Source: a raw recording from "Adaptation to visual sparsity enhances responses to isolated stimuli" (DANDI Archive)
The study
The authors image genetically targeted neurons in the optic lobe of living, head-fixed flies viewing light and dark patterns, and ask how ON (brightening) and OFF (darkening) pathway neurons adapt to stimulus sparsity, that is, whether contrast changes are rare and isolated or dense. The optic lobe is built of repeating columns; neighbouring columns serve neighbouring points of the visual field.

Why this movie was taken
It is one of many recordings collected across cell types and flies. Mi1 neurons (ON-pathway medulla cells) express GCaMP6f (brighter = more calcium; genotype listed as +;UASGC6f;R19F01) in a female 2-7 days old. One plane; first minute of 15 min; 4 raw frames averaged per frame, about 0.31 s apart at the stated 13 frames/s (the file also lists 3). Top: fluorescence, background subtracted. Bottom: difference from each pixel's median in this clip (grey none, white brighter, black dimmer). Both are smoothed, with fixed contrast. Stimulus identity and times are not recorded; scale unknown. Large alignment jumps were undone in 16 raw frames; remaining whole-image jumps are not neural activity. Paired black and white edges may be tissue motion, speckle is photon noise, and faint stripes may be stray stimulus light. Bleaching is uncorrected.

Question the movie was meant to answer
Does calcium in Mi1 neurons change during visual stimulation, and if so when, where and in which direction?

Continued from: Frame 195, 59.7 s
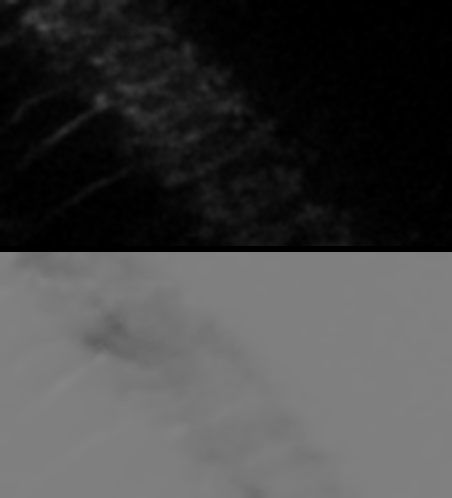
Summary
Mi1 neurons carry local brightening signals through the medulla, column by column. In other work, brightening reduces glutamate release from L1, and together with GABAergic circuits (PMC6845231) this lifts inhibition from Mi1; its calcium rises and it excites T4.

Here, calcium first rose and fell nearly together across the sampled columns, twice weakly by 4.9 s and then in six strong pulses about 2.1 s apart between 5.5 and 17.5 s. The pulses then stopped. From about 19 to 26 s calcium rose slowly and held, mainly in the middle columns. Four ordered waves followed, each front crossing the band in about 0.6–1 s: from the end opposite the far columns at 26.5–28.0 s, from the far columns at 37.8–39.1 and 45.2–46.8 s, and again from the opposite end at 55.4–56.6 s. Between them came quiet periods, rises in the outermost far columns (37.2, 47.7 s, weakly at 40–41 s), and a slow shared rise from 52.6 s that fell in near-unison at 55.1 s.

Shared brightness changes, then moving bright edges, probably drove this. T4's direction computation was not observed, and adaptation was not tested.

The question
Partly answered. Mi1 calcium clearly rises and falls, in arbors across all the sampled columns and probably in their cell-body fibres. The cleanest rise is 15.4–16.0 s and the cleanest falls are 0.9–1.8 and 16.3–17.5 s, because the arbors change almost in place. The ordered waves, especially 38.2–39.1 and 55.7–56.6 s, show that columns can rise and fall at different times, which neither tissue motion nor whole-field stray light explains. A visual cause is likely: in two other flies of the dataset, one with labelled Mi1 and one with Tm2, waves also cross the band about every six seconds with alternating direction, and at times that agree within about a second. However, stimulus identity and times are missing here, so visual causation, ON selectivity and adaptation cannot be shown. The six pulses show no decline in peak height, but shifting planes prevent reliable comparison of response sizes.

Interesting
1. Calcium waves cross the columns in both directions. They probably trace moving edges across the retinotopic map; spread between columns or internally generated activity is less likely. I am confident of the order, fairly confident of the cause. Map each column's receptive field, then compare wave timing with edge speed, static flashes and darkness.

2. The columns switch from regular, near-unison pulses to a slow, uneven rise and then sequential responses, beginning after 17.5 s. A change from full-field to patterned stimulation would explain this, but so might altered network or behavioural state. I am confident of the switch, unsure why. Align it with a stimulus log, and record the fly's movements under repeated identical stimuli.

3. The outermost far columns sometimes respond alone (47.7 s, weakly at 40–41 s) or well before their neighbours (37.2 s). They may view something the other columns do not, such as the border of the stimulus display, or a local object. Confidence in the events is high, in the cause low. Image a wider field with mapped receptive fields.

4. Fibres brighten with nearby arbors, with no consistent delay: during the pulses two prominent fibres peak with the arbors and a third about 0.3 s later. They also stand out beside dim arbors, as at 35.7 s. Fast volumetric imaging of single Mi1 cells with a red structural marker could separate delay from focus.

